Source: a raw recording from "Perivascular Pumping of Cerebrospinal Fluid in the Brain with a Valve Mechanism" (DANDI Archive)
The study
The authors image penetrating branches of the middle cerebral artery in living mice by two-photon microscopy, at two depths (0 and 100 µm), to ask how arterial wall motion could affect cerebrospinal fluid in the spaces around these vessels. Whiskers are stimulated with air puffs to study the blood-flow response to neural activity.

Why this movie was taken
It is one of many recordings made with the same protocol, not chosen for what it shows, and may be uneventful. It is recording 7 of male C57BL/6JRj mouse 311, 80 days old, at 0 µm, the upper plane. FITC dye in the blood (excitation 910 nm) makes vessel lumens bright, so their width reports vessel diameter; the vessel wall and surrounding fluid are not labelled. One grayscale panel: the round profile near the centre is the penetrating artery in cross-section; other vessels lie around it. Timing: baseline 0 to 30 s, air puffs 30 to 60 s (protocol timing), no stimulus 60 to 89 s. Each of 178 frames averages 57 raw frames (about 0.5 s), so heartbeat pulsation is not resolved. Contrast is fixed (gamma 0.8); motion and bleaching are uncorrected. Comb-like edges are a scan artefact. Scale is not recorded; the picture may be rotated or mirrored.

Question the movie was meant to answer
Does the artery's width, shape or position change across the baseline, air-puff and post-stimulus periods, and if so, when and how?

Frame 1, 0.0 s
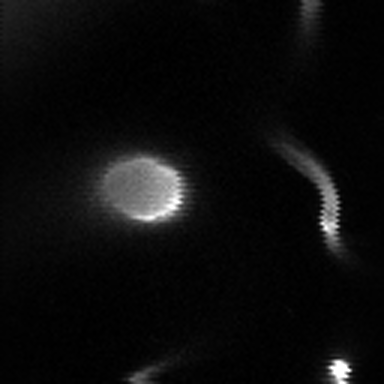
The penetrating artery carries blood from a surface branch of the middle cerebral artery down into the cortex, and here it is cut nearly crosswise. FITC fills its plasma, so the round, sharply bounded profile is the lumen. Around it, in the dark, lie the unlabelled endothelium, a ring of smooth muscle and the fluid-filled perivascular space. Smooth muscle sets the calibre: calcium-driven myosin activity holds it partly contracted against blood pressure. In other work, active neurons, interneurons and probably astrocytes and endothelium signal this muscle to relax, widening the artery within seconds. Air puffs to the whiskers will test that here; a widening wall would squeeze the surrounding fluid space, and its recoil would reopen it.

At the start of baseline the artery is open and perfused, slightly oval, perhaps because it is cut a little obliquely. Its plasma signal is brightest in a crescent along one edge, possibly a cell-poor plasma layer beside the wall, since red cells exclude the dye from the core, though a tilted vessel could look similar. Narrower neighbouring vessels also hold dye; their type cannot be told from this frame. One frame gives a reference calibre, but not how much tone the muscle holds or whether it is already fluctuating.

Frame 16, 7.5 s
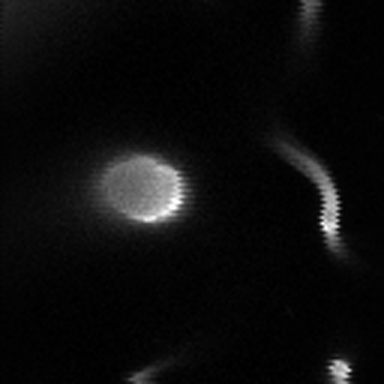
The artery's smooth muscle is holding nearly steady tone through this first quarter of baseline. The lumen stays open and slightly oval in the same place, and the slender neighbouring vessel keeps its course and width. At 7.5 s the lumen reaches perhaps a few percent farther out on two adjoining sides, and a shallow step shows in its outline. Slow relaxation of the muscle, as in the spontaneous vasomotion known from awake and lightly anaesthetised cortex, could do this, but so could slight tissue movement through the focal plane, so I would not yet call it dilation.

The bright crescent keeps its position along the wall, so it reflects a lasting feature of flow or geometry rather than a passing clump of cells; this does not separate a plasma layer from tilt. The brightest small vessel dims and turns patchy by 2.5 s and stays so, probably through changed red-cell content or a small focal shift.

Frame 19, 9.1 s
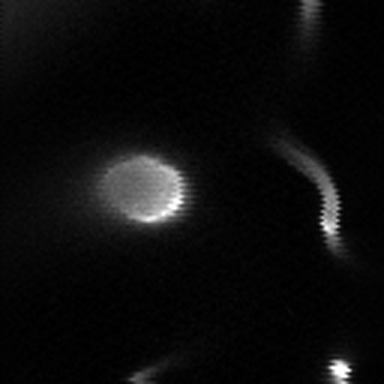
The artery's smooth muscle still shows no abrupt change in tone. Over these 1.6 s the lumen gains less than 1% in width and keeps its position, and the slender neighbour holds its course and calibre. The shallow step in the artery's outline looks smoother at 9.1 s, and the dye-bright crescent now continues more evenly along that side. A local contraction of one muscle cell is unlikely to appear and vanish so lightly; a small tilt or shift of tissue through the focal plane, perhaps with breathing, is the simpler guess for the outline. The width itself has not fallen back: it is about 2.5% above its value at 0 s, so a slow, slight relaxation since the start remains possible.

The brightest small vessel regains a fuller, more even dye signal from about 8 s, so its earlier dimming was reversible rather than lasting. Changing red-cell content or slight focal movement could each explain that. The baseline therefore carries small fluctuations that any later stimulus response must exceed.

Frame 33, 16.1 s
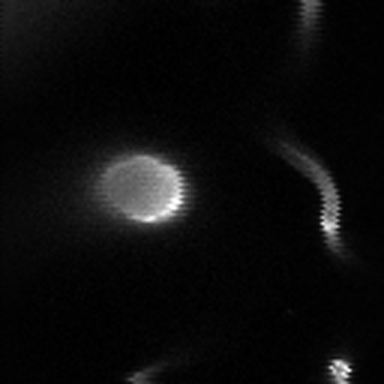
The artery's smooth muscle has probably been relaxing slowly and slightly through the first half of baseline. From 9.1 s the lumen widens by a further 1 to 1.5%, reaches a broad maximum near 13 s, and is still about 1% wider at 16.1 s, in the same oval shape and place, with the dye-rich crescent against the same wall. Counted from 0 s the gain is 3 to 4%, spread along both axes and well above frame-to-frame scatter of about 0.3%. Slow vasomotion of low amplitude would look like this, and so could gradual settling of the tissue through focus; the slow pace argues against a sudden dilating signal.

The shallow step in the artery's outline is back by 16.1 s, and the brightest small vessel is patchy again from 10.1 s onward. Both features were also present at 7.5 s, so the smooth outline and even dye at 9.1 s look like a brief departure. Because two separate vessels changed together, a short tissue movement, blurred by frame averaging, is a likelier guess than independent changes in red-cell content or muscle tone. The slender neighbour dims by about a tenth late on without clearly narrowing.

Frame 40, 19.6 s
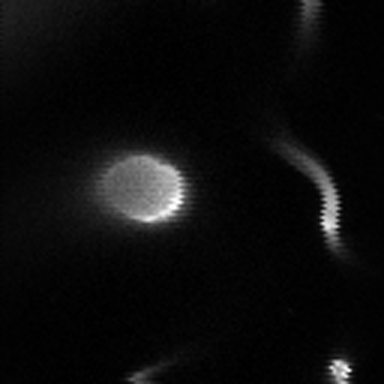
The artery's smooth muscle holds its calibre unchanged two-thirds of the way through baseline: between 16.1 and 19.6 s the lumen keeps its width, oval shape and position, with the same dye-rich crescent and shallow step along its wall. The unlabelled fluid space around it is therefore probably not being squeezed or reopened by any slow wall movement large enough to resolve here.

The slender neighbour brightens slightly at 18.6 s, dims at 19.1 s, and at 19.6 s carries stronger, more even dye along its curved stretch without clearly widening. Fewer red cells passing during that half second would leave more labelled plasma and could do this with no change in wall tone. A small focal shift also remains possible, since the faint ends of other vessels reach a little farther. The brightest small vessel stays patchy, so the two small vessels do not always fluctuate together.

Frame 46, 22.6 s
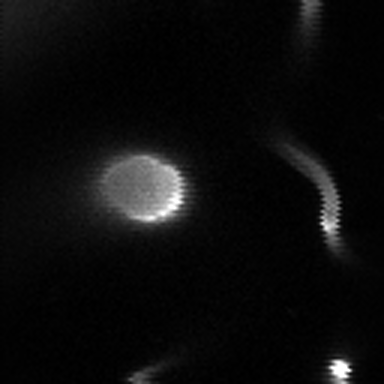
The artery's smooth muscle still holds its calibre three-quarters of the way through baseline: the lumen keeps its width to within 1%, and its oval shape and place, from 19.6 to 22.6 s. By 22.6 s the dye stands out a little more along the wall, in the crescent and faintly along the opposite side, with no outward movement of the edge. A cell-poor plasma layer could look like this, but the change is small and a slight focal shift could mimic it.

The slender neighbour loses its extra dye signal from about 20.6 s, and its margins now look slightly brighter than its core. More red cells travelling along its axis, displacing labelled plasma, would probably do this without constriction. Meanwhile the brightest small vessel fills in at 21.6 s and is still full at 22.6 s. It does so while the artery keeps its shallow step, so the shared tissue movement I suggested at 16.1 s now looks less likely; local changes in red-cell content fit better, though uneven tilt of the tissue remains possible.

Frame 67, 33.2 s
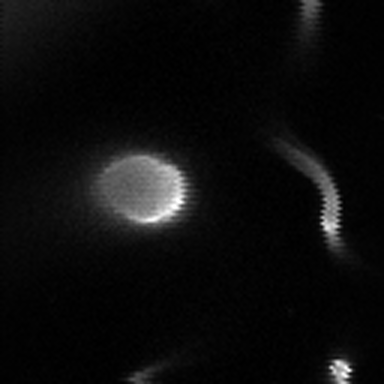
The artery's smooth muscle is beginning to relax, about 3 s after the scheduled start of the air puffs. In late baseline the lumen first narrowed slowly by about 2%, to 28.7 s, then returned to its mean baseline width by 30.2 s and stayed within 1% of it until 32.2 s. It is 2% wider at 32.7 s and 5% wider at 33.2 s, equally along both axes. The wall has moved outward on every side, most at the lower margin, so sideways drift cannot explain it, and the step is far above frame-to-frame scatter of about 0.3%. The slender neighbour keeps its width, which argues against a large focal change, although a small one in a tilted artery remains possible.

In other work, sensory-evoked dilation starts within a few seconds as signals from active neurons lower smooth-muscle calcium; this timing fits. If it persists, the wall would be pressing into the unlabelled fluid space or the tissue beyond it. The dye-rich crescent has also become slightly dimmer, and the lumen as a whole has lost about 6% of its plasma signal, so more than the wall is changing. The brightest small vessel was patchy again by 24.1 s, before the puffs, so its fuller signal at 22.6 s was brief and its patchiness is not a stimulus response.

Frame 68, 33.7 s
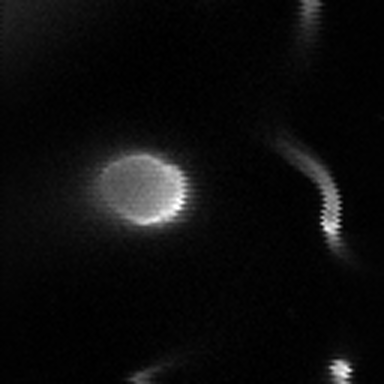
The artery's smooth muscle keeps relaxing quickly: the lumen grows from 5% above baseline width at 33.2 s to nearly 8% at 33.7 s. It gains 2 to 3% along both axes, and the wall moves outward on every side by a similar amount. Widening all round fits relaxation of the whole muscle ring better than a change of tilt, which would mainly stretch one axis. A step of this size in half a second is about ten times the frame-to-frame scatter, so early dilation is now well supported, although the cause of the relaxation is not shown.

The slender neighbour keeps its width but sits slightly farther from the artery than in baseline, by about a third of the local wall movement. The widening wall could be pushing on tissue through the fluid space, or the tissue could have moved a little. The dye-rich crescent dims further as the lumen widens. More red cells within the plasma could do this, and so could overlying vessels filling with blood and absorbing light, an effect measured in two-photon imaging of mouse cortex (PMC12119086).

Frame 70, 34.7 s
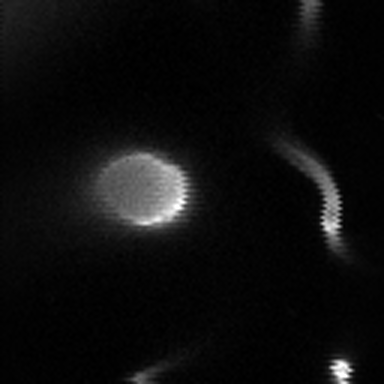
The artery's smooth muscle yields further and then slows, nearly 5 s into the scheduled air puffs. The lumen reaches 9% above baseline width at 34.2 s and stays at 9% at 34.7 s. Nearly all of this gain is across its short axis, by 2 to 3%, while the long axis barely changes, so the oval becomes slightly rounder. The crescent side and lower margin move outward most, and the side away from the crescent retreats a little. The dilation therefore continues together with a very small shift of the whole profile toward the crescent.

The surrounding vessels support both parts of that reading. The slender neighbour has moved about the same small distance in the same direction, its lower tail and upper stretch are brighter, and the faint vessel below the artery has brightened too. Slight tissue movement through focus could explain this, perhaps as the widening artery pushes on its surroundings. The brightest small vessel fills in again from 34.2 s, as it did during baseline, so this need not be a stimulus response.

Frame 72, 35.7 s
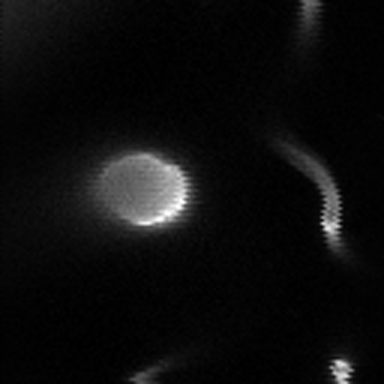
The artery's smooth muscle holds its probable early relaxation rather than yielding further: between 34.7 and 35.7 s the lumen keeps its width across both axes to within frame-to-frame flicker. The small short-axis gain suggested at 34.7 s has therefore not grown into a continuing expansion. If the wider calibre is real dilation, relaxing signals and remaining tone are probably near balance for this second, and the wall is pressing little farther into the fluid space. The shallow step in the outline and the dye-rich crescent persist, the crescent slightly more continuous.

The slender neighbour loses dye signal along its upper stretch in two successive frames, while keeping its course and width. More red cells in its plasma, perhaps with rising flow, could dim it without constriction, but a slight focal shift could too. Similar dimming occurred in baseline, and the brightest small vessel turns patchier again, so neither change can be assigned to the puffs.

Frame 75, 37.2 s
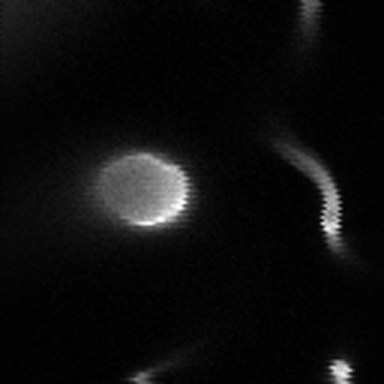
The artery's smooth muscle is holding its relaxed calibre, with a slight further yield, about 7 s into the scheduled air puffs. From 35.7 to 37.2 s the lumen gains just under 1% in width, shared by both axes, and stands about 10% above its baseline mean. The dilation that began near 33 s has therefore not reversed, and any push of the wall on the unlabelled fluid space is being sustained or very slightly increased.

The slender neighbour regains dye signal along its curved stretch by 37.2 s without clearly widening, so its dimming at 35.7 s was brief and not a lasting rise in red-cell content. The brightest small vessel stays patchy through 36.7 s and is only slightly fuller at 37.2 s. Passing changes in red-cell content or a small focal shift could explain both, as in baseline. The neighbour remains slightly farther from the artery than in baseline, as it has since the artery widened.

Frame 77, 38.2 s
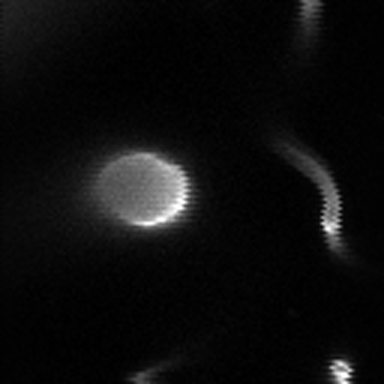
The artery's smooth muscle is relaxing again, in a second step of the same dilation, about 8 s into the scheduled air puffs. From 37.2 to 38.2 s the lumen gains about 2% along each axis, taking it from 10% to 12% above baseline width. The wall moves outward on every side, most on the side away from the crescent and at the lower flank, so the crescent-side wall is not simply drifting. Relaxing signals therefore still outweigh tone, and the wall presses farther into the unlabelled fluid space. In awake mice, arteriole dilation also progresses as whisker stimulation is sustained, with an early and a late component (PMC9780254), so a growing response at this time would not be unusual.

The slender neighbour dims along its curved stretch, slightly by 37.7 s and more by 38.2 s, without narrowing. The brightest small vessel shows a darker core inside a dye-bright margin at 38.2 s. Red cells displacing plasma from the core would probably do this in both vessels, but a small focal shift remains possible. Similar swings occurred in baseline, so they are not evidence of a stimulus-driven flow change.

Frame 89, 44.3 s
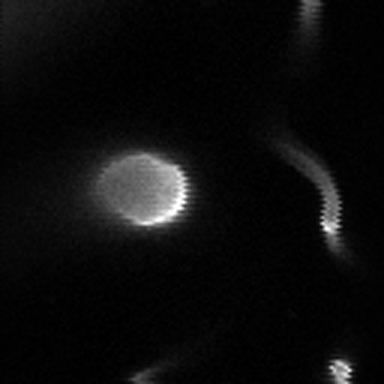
The artery's smooth muscle has passed its greatest relaxation and is regaining tone while the scheduled air puffs continue. The lumen peaks near 38.7 s at about 13% above baseline width, which is a cross-section more than a quarter larger. It stays close to that until about 41 s, then narrows steadily to 8% by 44.3 s. Both axes shrink and the wall draws in on every side, more at the lower margin. Over a third of the dilation has therefore been lost about 14 s into the puffs. Partial recovery during continued stimulation can follow fading or adapting neuronal drive; neither is recorded here. The recoiling wall gives back part of the room it had taken from the unlabelled fluid space and tissue.

The slender neighbour keeps its width and moves part of the way back toward the artery as the lumen narrows, so the small displacement of nearby tissue follows the artery's calibre. The dye-rich crescent brightens over the same seconds. The brightest small vessel keeps a darker, patchy core, probably from red cells displacing plasma, as in baseline.

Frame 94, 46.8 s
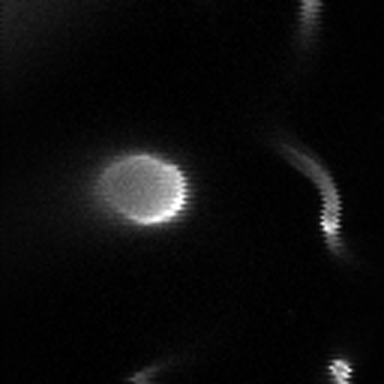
The artery's smooth muscle goes on regaining tone about 17 s into the scheduled air puffs. From 44.3 to 46.8 s the lumen narrows from 8% to 5% above baseline width, with similar loss along both axes. The wall draws in on every side, most at the lower margin and the adjoining flank. The steps are several times larger than frame-to-frame scatter and continue the narrowing since about 41 s, so this is real constriction, leaving well under half of the peak dilation. Smooth-muscle calcium and myosin activity are probably rising again even though the puffs are scheduled to continue. The recoil gives room back to the unlabelled fluid space and tissue.

The slender neighbour moves back toward its baseline position as the artery narrows, and its upper stretch is fainter along an unchanged course. Matching movement of wall and neighbour favours a true change of calibre over a focal shift, which would not need to displace the neighbour. The brightest small vessel stays patchy, as in baseline, so it gives no sign of a stimulus-driven flow change.

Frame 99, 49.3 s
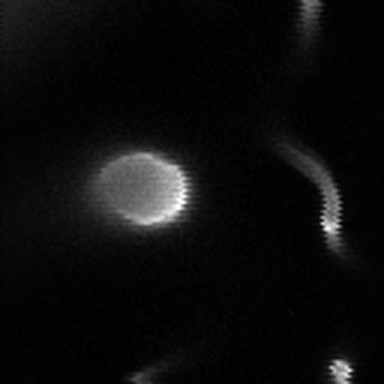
The artery's smooth muscle relaxes abruptly for a second time, about 19 s into the scheduled air puffs. The lumen bottoms out near 47.3 s at 5% above baseline width, is still near that at 48.3 s, then widens to 8% at 48.8 s and 10% at 49.3 s. Both axes grow by about 5% within that last second, and the wall moves outward by a similar amount on every side, so neither drift nor tilt of the vessel explains it. The speed matches the first dilation near 33 s, which suggests a fresh burst of relaxing signals and not slow loss of tone. A new bout of neuronal activity, arousal or movement, or spontaneous vasomotion could supply it; locomotion alone dilates cortical arteries in awake mice (PMC7556878), but behaviour is not recorded here. The wall again takes room from the unlabelled fluid space or tissue.

The dye-rich crescent and the lumen's plasma signal dim as the artery widens, much as near 33 s, so this dimming goes with dilation. The slender neighbour moves outward again by the same small distance as before without widening, and the brightest small vessel stays patchy.

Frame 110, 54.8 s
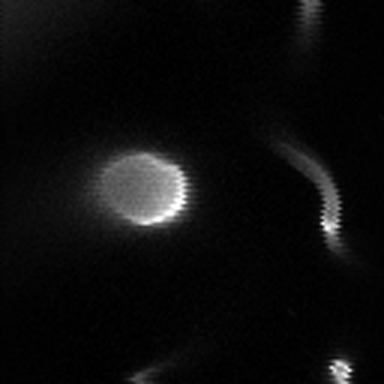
The artery's smooth muscle completes its second relaxation and then slowly regains tone, about 25 s into the scheduled air puffs. The lumen peaks near 50.3 s at 11% above baseline width, a little below the first peak, and narrows to 8% by 54.8 s along both axes. The wall draws in gradually on every side, at under 1% of width per second, while the relaxation had taken about a second. Slow recovery after quick relaxation fits muscle calcium and myosin activity rising again once a burst of dilating signals fades. The recoiling wall gives back part of the room it had taken from the fluid space and tissue, but the artery is still clearly dilated.

The dye-rich crescent brightens from about 51 s as the lumen narrows, while the shallow step sharpens again. Its thinning at 49.3 s was thus temporary and went with the widening. A thicker cell-poor plasma layer could brighten it, but geometry or light absorption by overlying vessels could too. The slender neighbour keeps its width and drifts partly back toward the artery, and the brightest small vessel stays mostly patchy, so neither shows a clear flow response.

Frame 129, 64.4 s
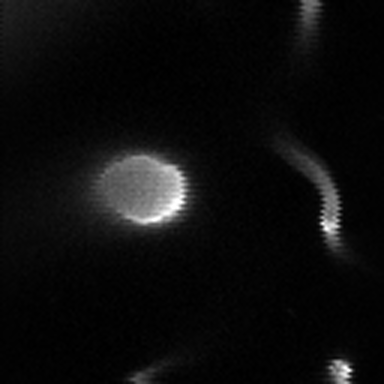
The artery's smooth muscle goes on slowly regaining tone across the scheduled end of the air puffs, and recovery is incomplete. The lumen narrows from 8% above baseline width at 54.8 s to 7% near 58 s and 5% by 64.4 s, along both axes. The wall draws in on every side, most opposite the crescent's lower end and least on the side away from the crescent. The narrowing was already under way before the puffs were due to stop and does not speed up at 60 s, so their end did not obviously trigger it. Muscle calcium and myosin activity rising again over many seconds would fit this pace. The recoil gives a little more room back to the unlabelled fluid space and tissue.

The slender neighbour keeps its width and continues to settle back toward the artery, which argues against a focal shift as the whole explanation. The dye-rich crescent shortens slightly at its upper end but keeps its brightness. The brightest small vessel fills briefly near 59 s and again near 62.5 s, as in baseline.

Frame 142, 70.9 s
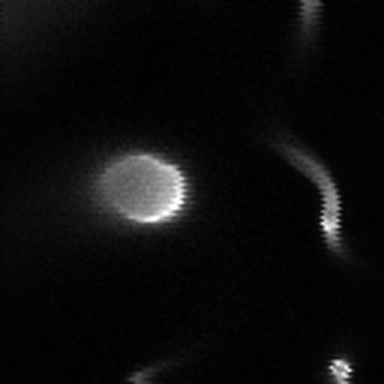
The artery's smooth muscle is still regaining tone about 11 s after the scheduled end of the air puffs. The lumen holds at about 5% above baseline width through 68.4 s, then narrows to 3% by 70.9 s along both axes. The wall draws in at the lower margin, the adjoining flanks and the crescent side, while the opposite wall stays in place. Slow recovery of calcium-driven contraction fits this continued narrowing. About a quarter of the dilation still remains, so the artery has not yet returned to baseline, and part of the room taken from the unlabelled fluid space and tissue is still occupied.

The slender neighbour keeps its course and width and remains very slightly outward, arguing against a large shift, though slight tilt through focus remains possible. The crescent stays bright. The brightest small vessel fills for a single frame at 65.9 s, and the faint vessel below the artery brightens at about the same time, while the artery's calibre holds. These changes in the small vessels therefore do not track arterial tone.

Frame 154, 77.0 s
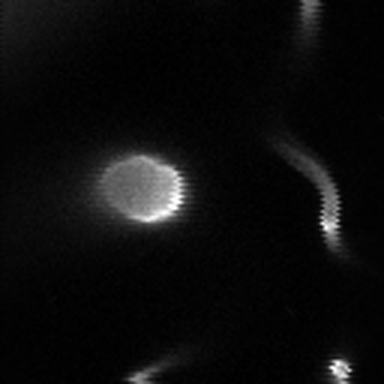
The artery's smooth muscle completes its return to baseline tone about 17 s after the scheduled end of the air puffs. From 70.9 to 76.0 s the lumen narrows from 3% to within 1% of its mean baseline width, along both axes, and it stays there at 77.0 s. The wall draws in mainly on the crescent side, its upper flank and the wall opposite the crescent's lower end. The narrowing seen by 70.9 s has therefore continued to its end, and contraction and blood pressure are back in balance. The room the dilated artery had taken from the unlabelled fluid space and tissue has been given back.

The slender neighbour keeps its width and is back at its baseline position, as expected if the artery's calibre had displaced it. The vessel below the artery brightens and reaches farther from about 75 to 77 s, so a slight focal shift probably also occurs. The artery's outline looks a little more angular at the end, which that shift or uneven tone around the muscle ring could produce. The brightest small vessel fills only briefly at 76.0 s, as in baseline.

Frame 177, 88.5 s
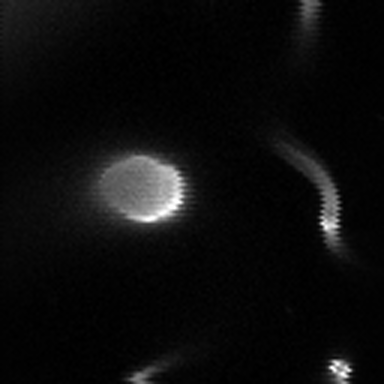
The artery's smooth muscle holds its recovered tone to the end of the recording, about 28 s after the scheduled end of the air puffs. From 77.0 to 88.5 s the lumen stays within about 1.5% of its mean baseline width along both axes, no more than it wandered before the puffs. The margin away from the crescent looks very slightly fuller late on, too little to call renewed dilation. Contraction and blood pressure therefore probably remain near balance, with no resolvable further squeezing or reopening of the unlabelled fluid space.

The angular outline softens, and the dye-rich crescent thins toward its upper end. The vessel below fades by 77.5 s and brightens again only at 88.5 s, so slight focal movement explains this better than uneven muscle tone. The brightest small vessel is fuller from about 77.5 to 84.5 s, its longest such spell, then patchy again without stimulation.

Overall, the artery dilates quickly from about 32.5 s to a peak 13% above baseline near 38.7 s, recoils to 5% near 47 s, dilates again to 11% near 50 s, and returns slowly to baseline by about 76 s. Widening along both axes, with a neighbour of nearly constant width, makes dilation much likelier than tilt or motion.

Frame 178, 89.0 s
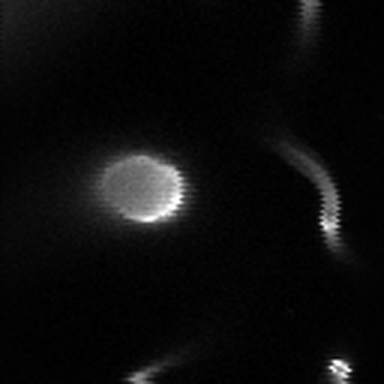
The artery's smooth muscle shows no resolvable change in tone over the last half second, about 29 s after the scheduled end of the air puffs. The lumen keeps its place and its oval shape, and its width rises by less than 1%, within the fluctuation of the preceding ten seconds. The soft margin away from the crescent may look very slightly fuller, as at 88.5 s, but this is still too small to call renewed dilation. Contraction and blood pressure therefore probably remain balanced, with no visible further squeezing or reopening of the unlabelled fluid space.

The dye-rich crescent stays against the same wall. The slender neighbour keeps its course and width and lies at its baseline position, and the brightest small vessel stays patchy. The recording ends with the artery within about 1.5% of its mean baseline width, so both dilations during the puffs were fully reversible.

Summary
The penetrating artery's smooth muscle sets its calibre by contracting against blood pressure, and signals from active neurons are known to relax it. FITC in the plasma marks only the lumen, so wall movement has to be read from the lumen edge. Through baseline the calibre drifted slowly by 3 to 4%, up to about 13 s and partly back by 29 s. From about 32.5 s the muscle relaxed quickly: the lumen was 9% above its mean baseline width by 34.2 s and peaked at 13% near 38.7 s, a cross-section more than a quarter larger. Tone then partly returned, leaving 5% at 47.3 s. A second relaxation, complete within about two seconds, brought the lumen to 11% at 50.3 s. It then narrowed slowly, with no change of pace at 60 s, to 5% at 64 to 68 s and to within 1% of baseline by 76 s, and stayed within 1.5% to the end. While wide, the wall must have taken room from the surrounding fluid space or tissue, and its recoil gave that room back. Neither the fluid nor its movement is visible.

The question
Yes for width; shape and position change little. The artery widens in two steps during the puffs, from about 32.5 to 38.7 s and from 48.3 to 50.3 s, with partial recovery between, and is back at baseline about 16 s after they end. Both axes change together, the short one slightly more (14% against 11% at the first peak), and the centre moves by little more than 1% of the artery's width. Outward movement on all sides, beside a neighbour of nearly constant width, makes drift or focus an unlikely cause. One trial cannot prove that the whiskers were the trigger. However, two other recordings of this mouse, one of them at 100 µm, and recordings of two other mice also begin to widen at about 33 to 34 s, with a first peak near 35 s. A whisker-evoked first dilation is therefore the best reading, although none of these recordings omits the puffs, and arousal or movement set off by them would look the same.

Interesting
First, the artery dilates twice during one scheduled puff train. This mouse's other recordings also re-dilate, but at different times (about 43 to 45 s and 55 to 60 s), so the later dilations are not locked to the protocol as the first is. Bouts of running or arousal, renewed neuronal firing or vasomotion could cause them; whisker stimulation prompts running in awake mice (PMC9780254), and running dilates cortical arteries (PMC7556878). Confidence in the event is high and in its cause low. Recording whisking, running and pupil size would test it.

Second, the slender neighbour moves away from the artery and back in step with its calibre (correlation 0.95), by about a fifth of the wall's movement. The dilating artery may push on tissue as well as fluid, as measured elsewhere (PMC7441569). Confidence in the movement is moderate to high, but the brightest small vessel moves similarly and the upper vessel does not, so a slight shift of the whole tissue is not excluded. The first dilation was larger on the crescent and lower sides, while the second was nearly even, which argues against a fixed tether. Registered recordings with labelled tissue would map the deformation.

Third, the artery's plasma signal falls by about 10% as it widens and recovers as it narrows, and the other recordings show the same trend. More red cells, or overlying vessels filling with blood and absorbing light, could cause this. The crescent keeps the same side throughout and in another recording of this mouse, so lasting geometry is a likelier cause than passing flow. Labelled red cells and fast line scans at several depths would separate these.

